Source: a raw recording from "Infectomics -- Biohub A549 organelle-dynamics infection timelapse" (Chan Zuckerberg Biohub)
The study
An archive of live A549 human lung adenocarcinoma cells carrying fluorescent organelle reporters, imaged in 3D over time on the Mantis label-free and light-sheet microscope, uninfected or infected with Zika or dengue virus. With this marker, the record lists nine dengue fields (well B4) and nine uninfected fields (well C3).

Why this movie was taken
It is one field of the dengue condition (MOI 5), part of a systematic collection for comparing organelles and cell form with and without virus; it was not chosen for what it shows. Top panel: fluorescence, green = H2B (nucleus), magenta = CAAX (plasma membrane). Bottom panel: label-free phase of the same field, one plane. No channel reports which cells are infected. 44 frames, 27.9 min apart, from 4.5 to 24.5 h after infection (taking the archive's 'hours post perturbation' as the first frame); 0.201 µm per pixel. Fluorescence is a projection that may not span the cells' whole depth, shown with gamma 0.7 and fixed contrast; the brightest parts can saturate. Bleaching, drift and focus are uncorrected. Fields of one well can overlap, so they are not independent replicates.

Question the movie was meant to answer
What, if anything, changes in the nuclei, plasma membrane and overall form of cells exposed to dengue virus over this period, and does it differ from uninfected cells?

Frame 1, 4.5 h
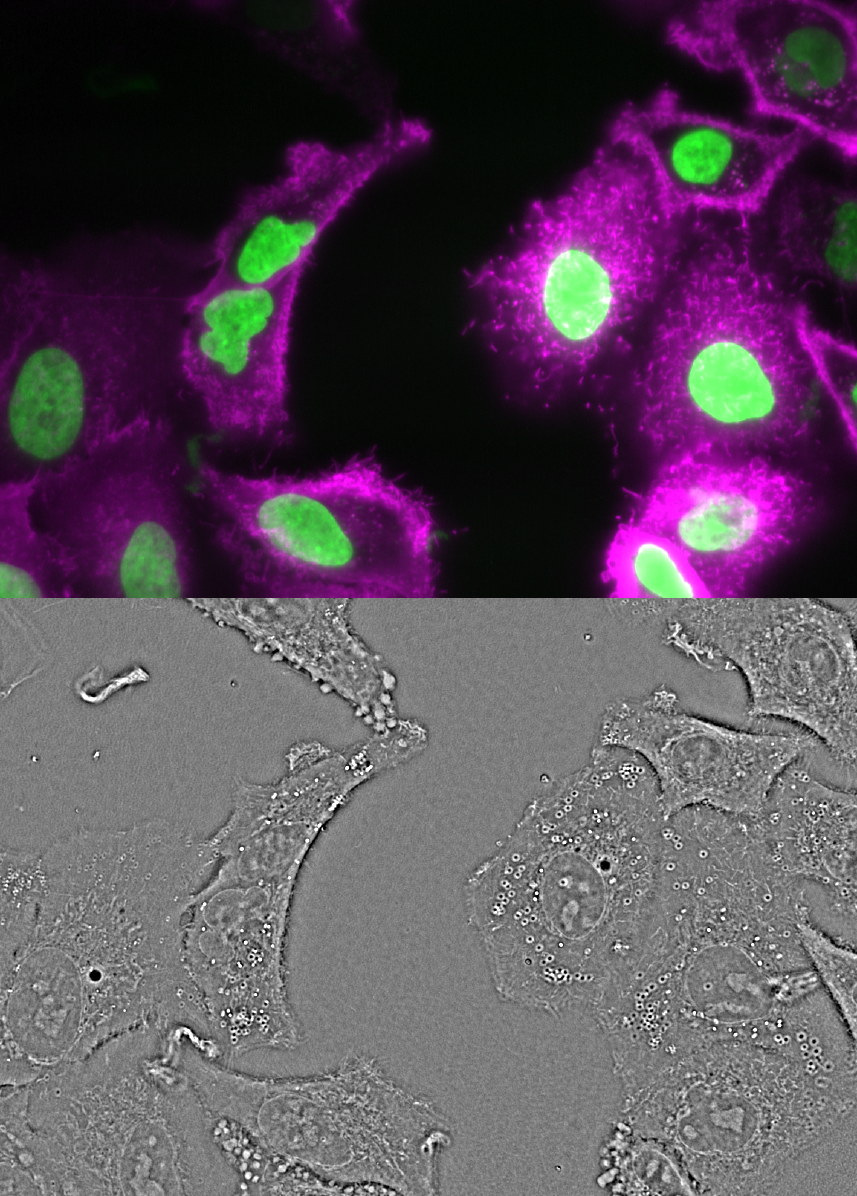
These are A549 cells, a lung adenocarcinoma epithelial line, sitting as loose islands with open substrate between them. H2B packs into nucleosomes and so reports chromatin; the CAAX tag is lipid-anchored to the inner face of the plasma membrane and also marks some internal membrane. Dengue virus is known to enter by endocytosis and replicate on remodelled ER in the cytoplasm, with new virions typically released from about half a day onward. At 4.5 h, incoming genomes are probably only starting to be translated, and neither marker reports infection, so the experiment asks whether nuclei and cell surface change later.

For now most cells look viable and attached. They spread flat, their chromatin is in interphase with nucleoli visible in phase, and no mitotic figures appear. Short CAAX-rich projections, probably microvilli and filopodia or retraction fibres, cover the surfaces and fringe the free edges. Several cells carry many ring-like vesicles or droplets, whose identity phase alone cannot settle. The population is already uneven: reporter levels differ widely, two neighbouring nuclei in an elongated cell or closely paired cells are lobed, and an upper cell has a knobbly, blebbed margin. So early, these features cannot be credited to virus; they form the baseline.

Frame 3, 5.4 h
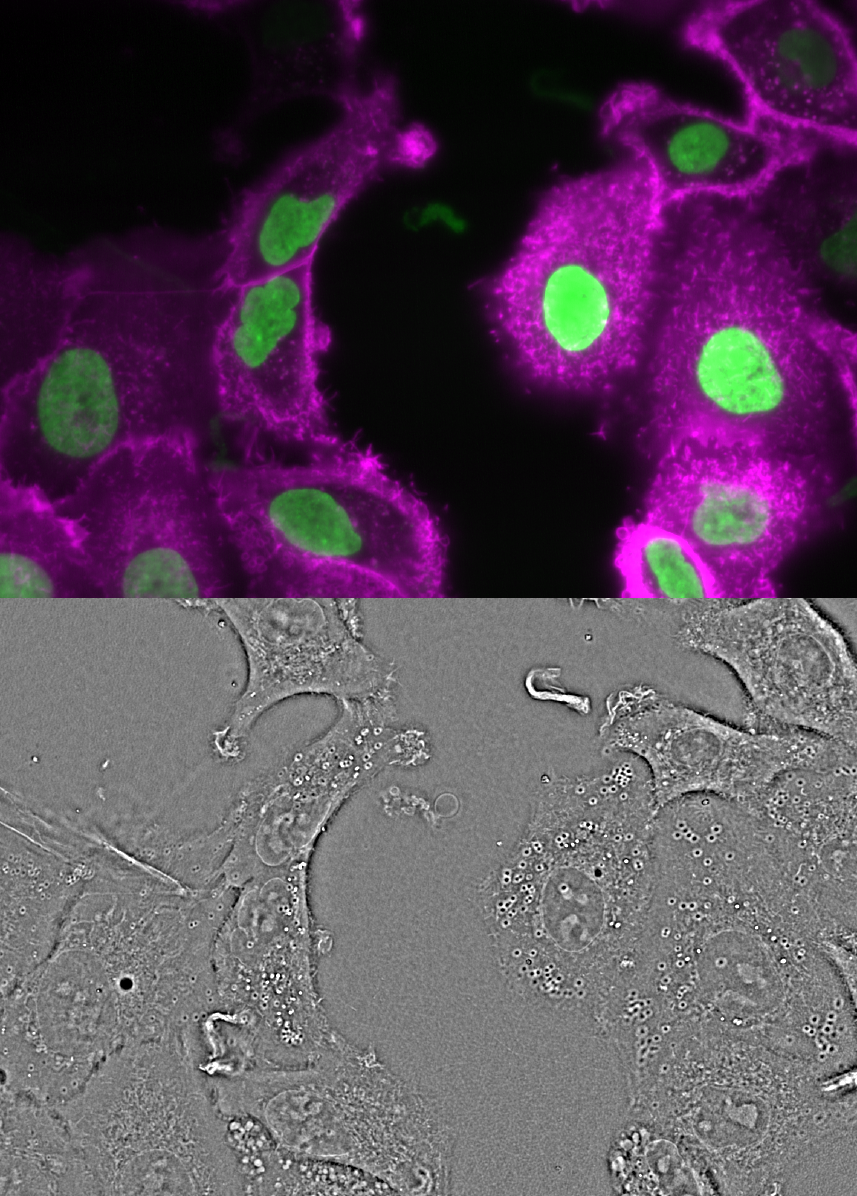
The cells are mainly remodelling their edges and crawling. Nuclei of the left-hand island move up to about 6 µm toward the open substrate, while those across the gap shift 3 µm or less and substrate debris stays put, so this is crawling and not stage drift. The lower cell of the lobed pair pushes out a CAAX-rich, folded protrusion at 5.0 h that is mostly gone by 5.4 h, when a similar knob sits at the upper cell's tip. Such quick turnover suggests actin-driven ruffling at trial leading edges. The vesicle-rich cell across the gap instead draws in its free margin.

The upper cell that looked blebbed loses its knobbly edge and flattens around a concave margin, which argues against early death; it may have been respreading, perhaps after division. A CAAX line runs between the two lobed nuclei, favouring two apposed cells over one binucleate cell.

Chromatin stays in interphase, its lobes persist, and the ring-like vesicles remain. Ordinary motility explains these changes without invoking dengue.

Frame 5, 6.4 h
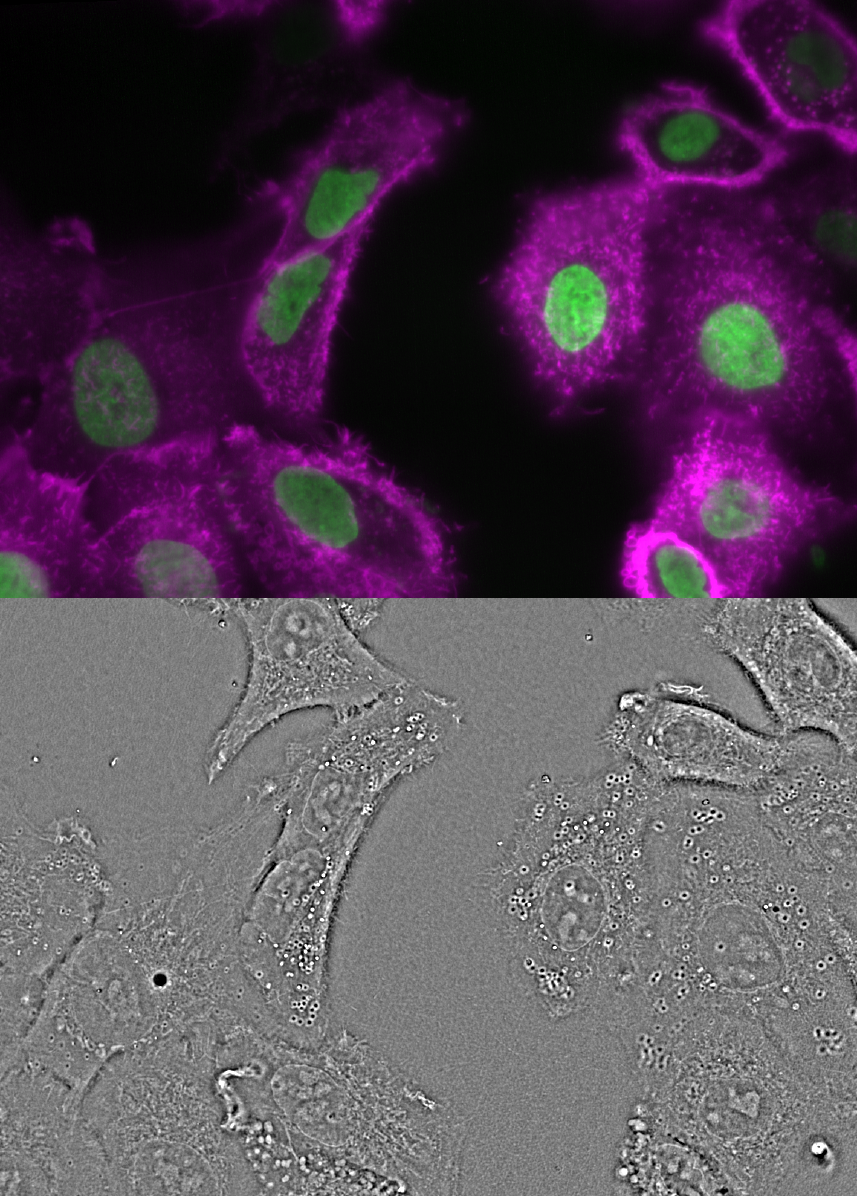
The left-hand island keeps migrating into the gap, and the lobed pair now behaves like polarised, crawling cells. Its upper nucleus moves about 10 µm in under an hour, while the vesicle-rich cell's nucleus stays still and its neighbours shift at most 5 µm. The upper cell's CAAX-rich knob shrinks by 5.9 h and is replaced by a broad front meeting the cell above, as the lower cell narrows into a tapered tail. That sequence suggests protrusion in front and actomyosin-driven retraction behind. Both nuclei become smoother, so their lobes were probably mechanical deformation rather than permanent defects.

The vesicle-rich cell still draws in toward its nucleus. The small cell above it also pulls in its ends and compacts inside a CAAX-rich rim, but its interphase chromatin gives no sign of mitosis.

All nuclei lose H2B signal steadily while keeping their size and nucleoli; the brightest only seem to fade late because they were saturated before. Nuclei in uninfected fields dim just as fast, so this is bleaching by the imaging light and not chromatin loss. Nothing here points specifically to dengue.

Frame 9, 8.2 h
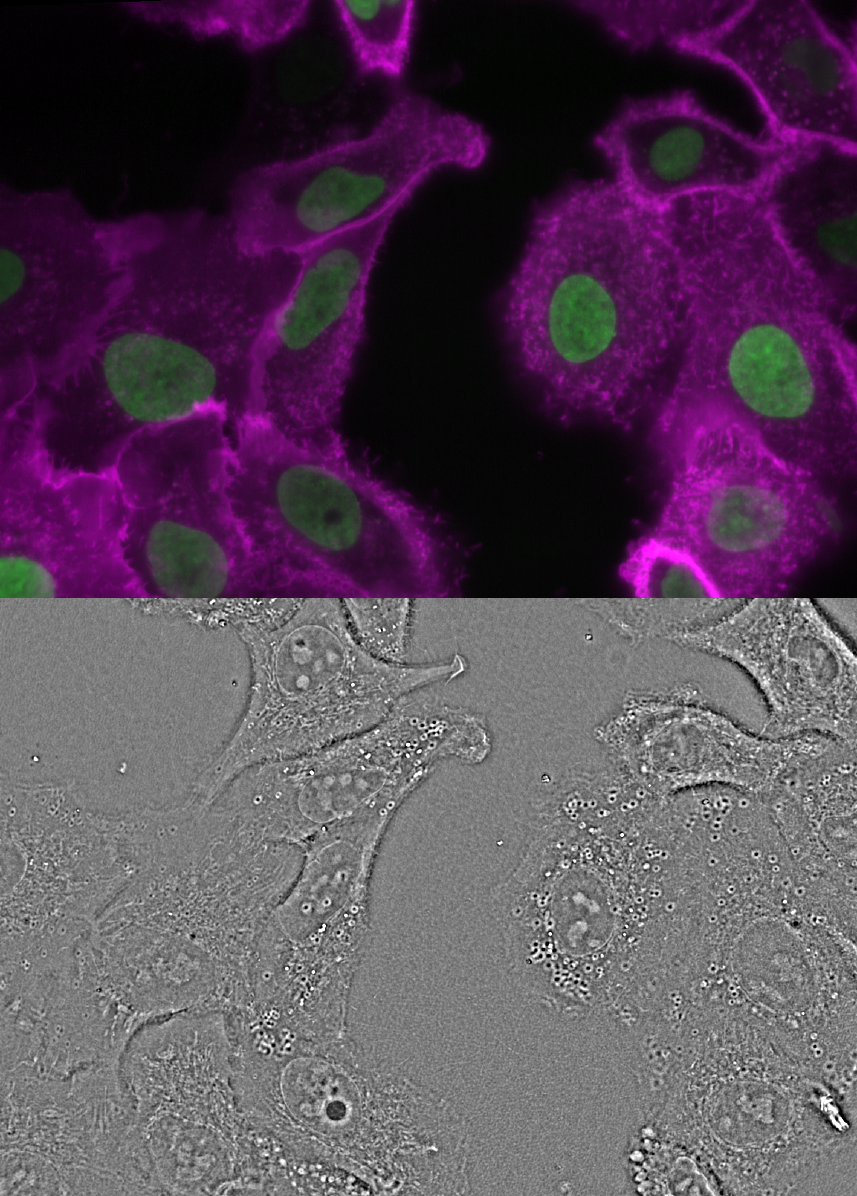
The islands are now consolidating as well as crawling: cells spread into spaces between neighbours and lengthen their contacts. In the left-hand island, the broad cell's nucleus moves about 7 µm toward the lobed pair and turns wider, while a lower neighbour pushes a rounded lamella up against it, leaving CAAX-rich seams where membranes probably abut, overlap or ruffle. The lower cell of the pair broadens its tapered tail and meets the cell below; a sharp CAAX seam supports two separate cells. The upper cell regrows a CAAX-rich knob by 8.2 h.

Across the gap, the vesicle-rich cell stops withdrawing and becomes rounder, with vesicles gathered beside its nucleus. The small cell above throws up a brief ruffle at 7.3 h, so its earlier compaction was not steady rounding.

From 6.8 h, a dense round body overlies one lower nucleus, where H2B has a matching hole: probably an indenting droplet or vacuole, or an intranuclear body. Uninfected cells also carry dense bodies in their cytoplasm. Otherwise chromatin remains in interphase, and none of this is virus-specific.

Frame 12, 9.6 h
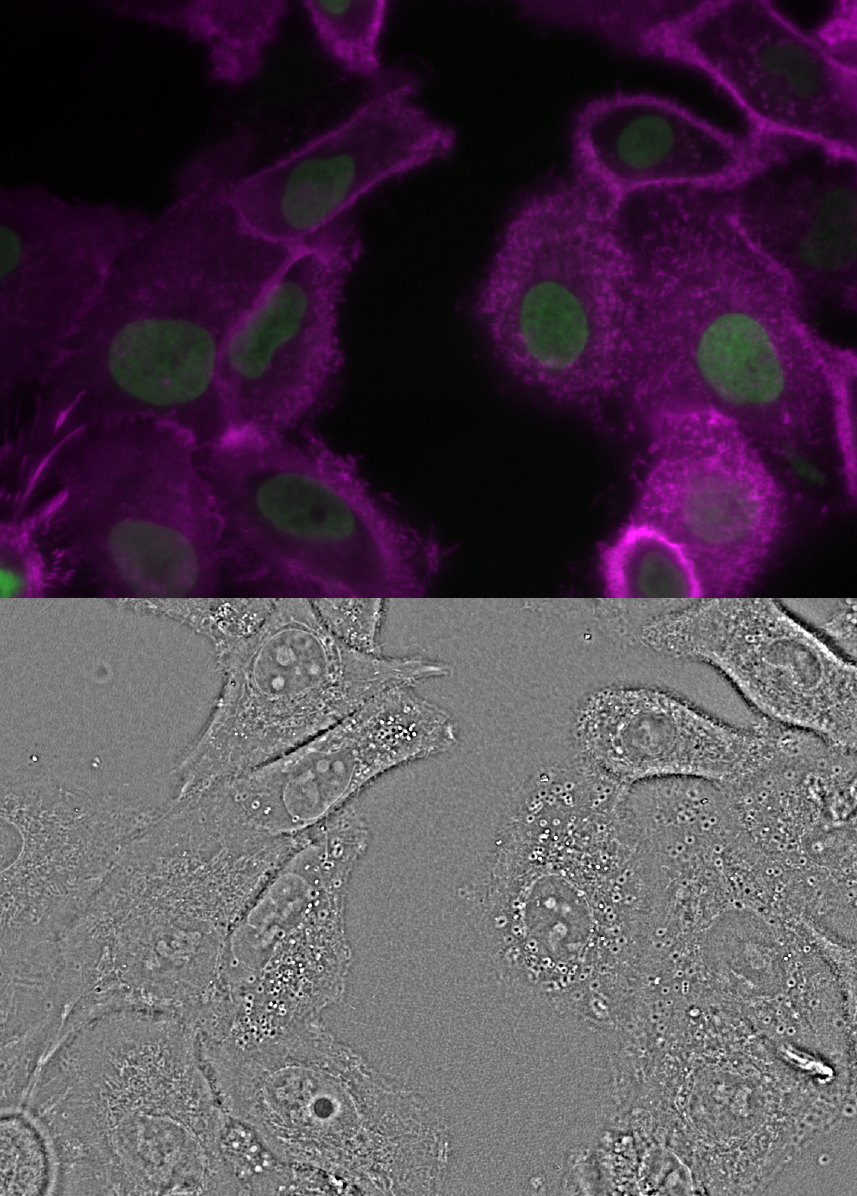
The clearest change is in the cell at the lower edge of the left-hand island, which rounds up between 9.2 and 9.6 h. It becomes a smooth, thick-edged body and leaves CAAX-rich fibres that look like retraction fibres on the substrate it vacated. This probably marks mitotic entry, with cortical tension rising as chromatin condenses. Its H2B cannot confirm that: this nucleus was already the brightest in view by 8.2 h, probably because it lies at the edge of the field and has bleached less. The cell lies partly out of view and shows no resolvable chromosomes, so detachment or death remains possible.

The lobed pair separates: the lower cell withdraws from its partner through a thinning neck, shortens and spreads toward the gap, with vesicles packed behind its nucleus. That nucleus becomes narrow and grooved again, supporting reversible squeezing as the broad neighbour's nucleus closes in. Across the gap, the small cell replaces its ruffle with a smooth, rounded front.

Substrate debris shifts with most cells, so about 4 µm of their movement is drift. The general dimming matches that of uninfected fields and is bleaching; no response is dengue-specific.

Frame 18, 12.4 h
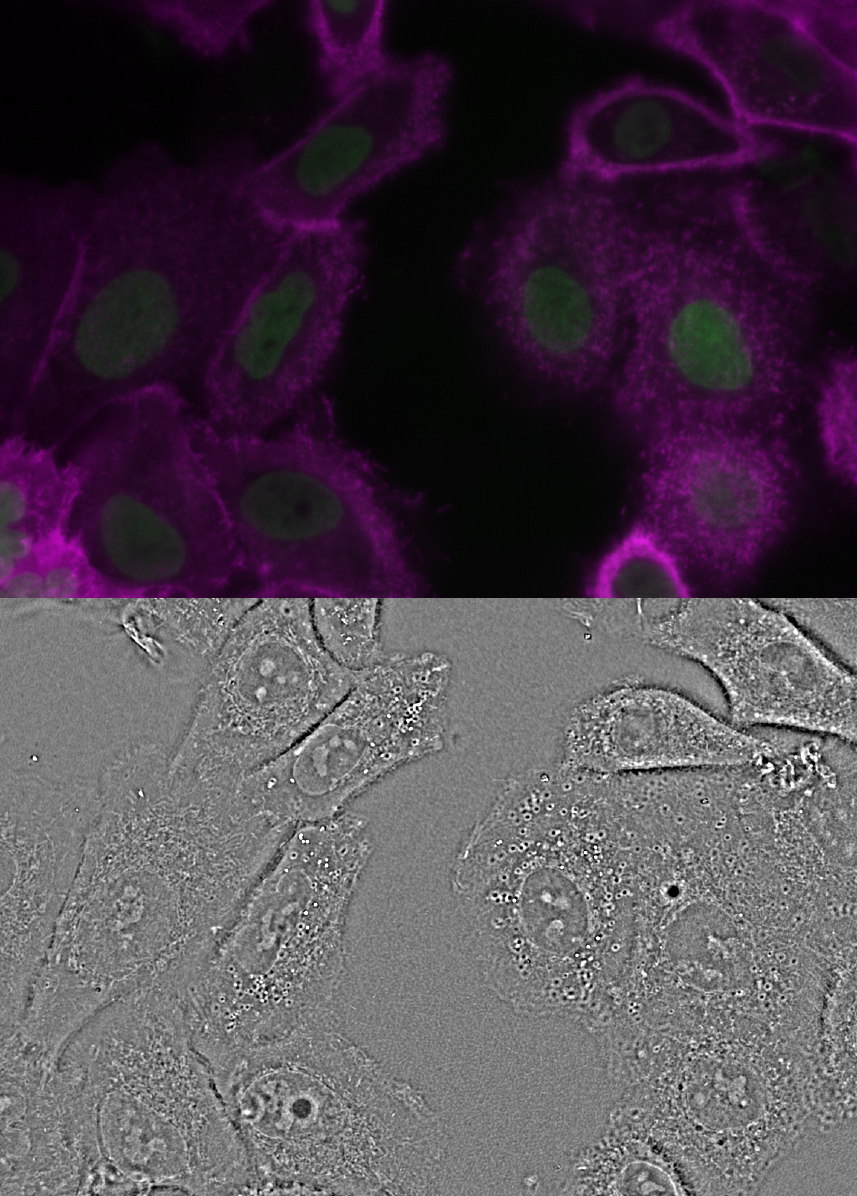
The cell that rounded up at the lower edge of the left-hand island respreads, which supports mitosis over death. It keeps a thick CAAX-rich rim and bright H2B at 10.1 h, flattens by 10.5 h, and then extends a ruffled margin over what look like two or more interphase nuclei. Division itself lies out of view, so these may not all be daughters.

The lobed pair rejoins: its members touch at a point around 11 h, then broaden the contact into a CAAX-rich seam, so their separation was temporary. The vesicle-rich cell re-extends a thin lamella into the gap, and the small cell above ruffles at 10.5 to 11.0 h before becoming a smooth wedge, probably under cortical tension.

A dense round body now sits outside the nucleus in the vesicle-rich cell's neighbour, perhaps a droplet or vacuole. At the age when virion release typically begins, these cells show no clear cytopathic change.

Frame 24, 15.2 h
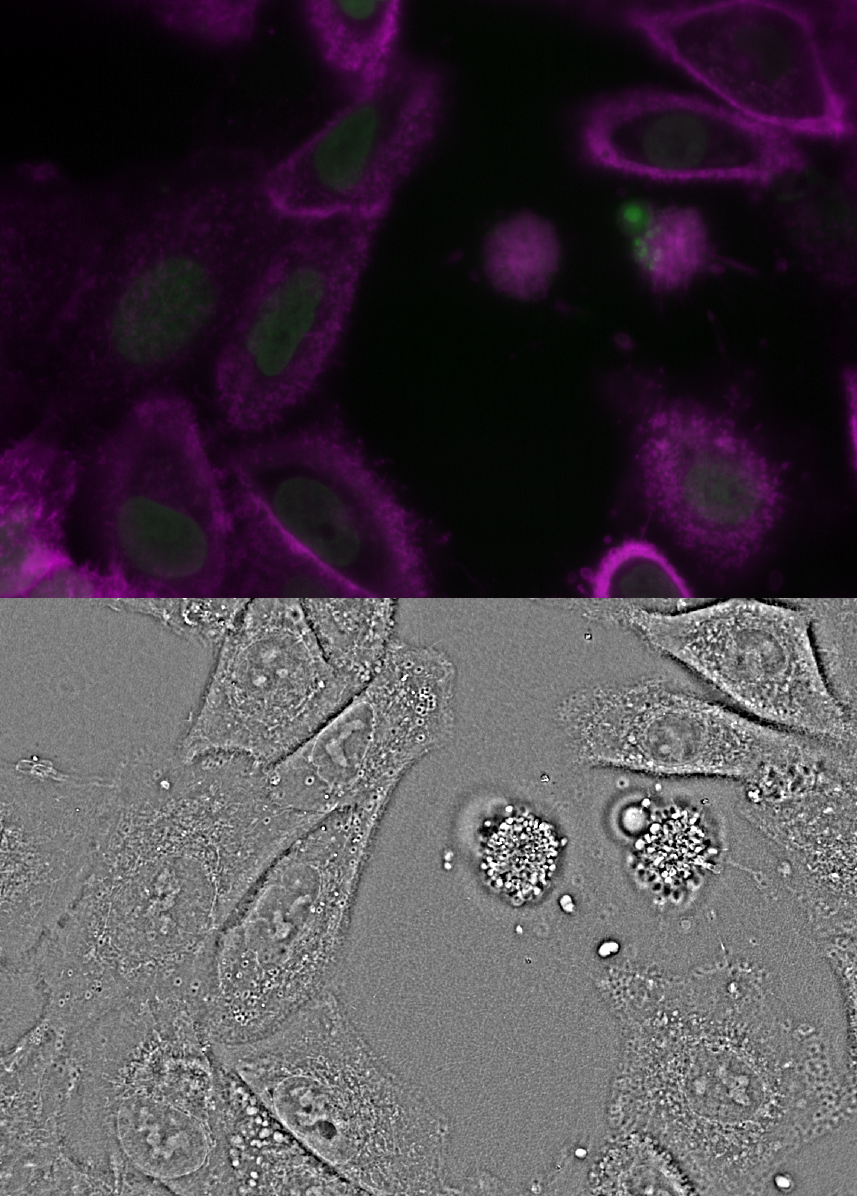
Two neighbouring cells across the gap die, probably by apoptosis, about half an hour apart. The vesicle-rich cell's neighbour is still flat, with an intact nucleus, at 12.9 h, but by 13.3 h it is a blebbed ball trailing thin CAAX fibres. The vesicle-rich cell first thins at its margin and gathers CAAX around its nucleus, which shrinks from about 180 to 150 µm² between 12.4 and 13.3 h, then collapses the same way by 13.8 h. Actomyosin contraction downstream of caspases typically drives such rounding and blebbing.

The neighbour's H2B is already broken into clumps along one side at 13.3 h and forms beads by 14.7 h, supporting nuclear fragmentation at or before collapse. By 15.2 h a smooth blister carries H2B signal, perhaps a large bleb as membrane integrity fails. The vesicle-rich cell's nucleus disappears from view, which could be dispersal or chromatin lying outside the projection. Both corpses shift position, so their adhesion is weak.

The surrounding cells keep intact interphase nuclei, and the small cell above spreads its blunt end again. None of three uninfected fields imaged the same way shows such a collapse by this age, which favours a dengue contribution; without infection status, light stress acting on infected cells or spontaneous death remains possible.

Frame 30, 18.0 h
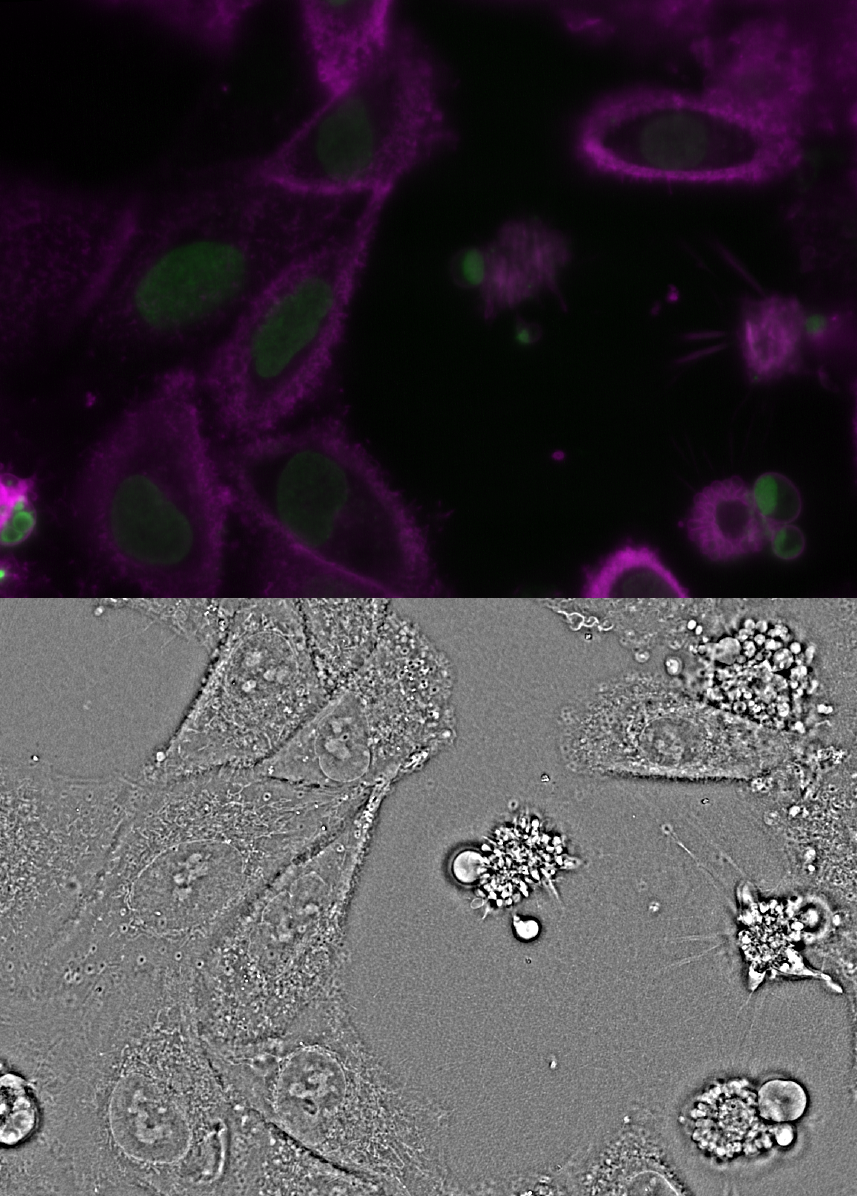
Cell death spreads to at least three more cells, each collapsing fast. Across the gap, the upper corner cell and the flat lower cell look spread and intact at 17.1 h, but both are blebbed masses by 17.5 h. At the lower left edge, the CAAX-bright cell that had respread at about 10.5 h retracts around 16.1 h and appears as a blebbed body with clumped H2B from 16.6 h, so having probably divided did not protect it.

The lower cell shows the sequence best: its H2B clumps inside a CAAX ring, then by 18.0 h lies in two blisters outlined by CAAX. Chromatin moving into membrane-bound blebs favours apoptosis with packaging into apoptotic bodies, over simple lysis. The vesicle-rich corpse also exposes H2B-bearing bodies, so its nucleus had probably not dispersed but lain outside the projection. Its neighbour shrinks into a spiky remnant.

The left-hand island and the wedge-shaped cell survive in interphase. Clustered, staggered death with no counterpart in three uninfected fields at this age fits a dengue effect over imaging light alone, though light may still add to it.

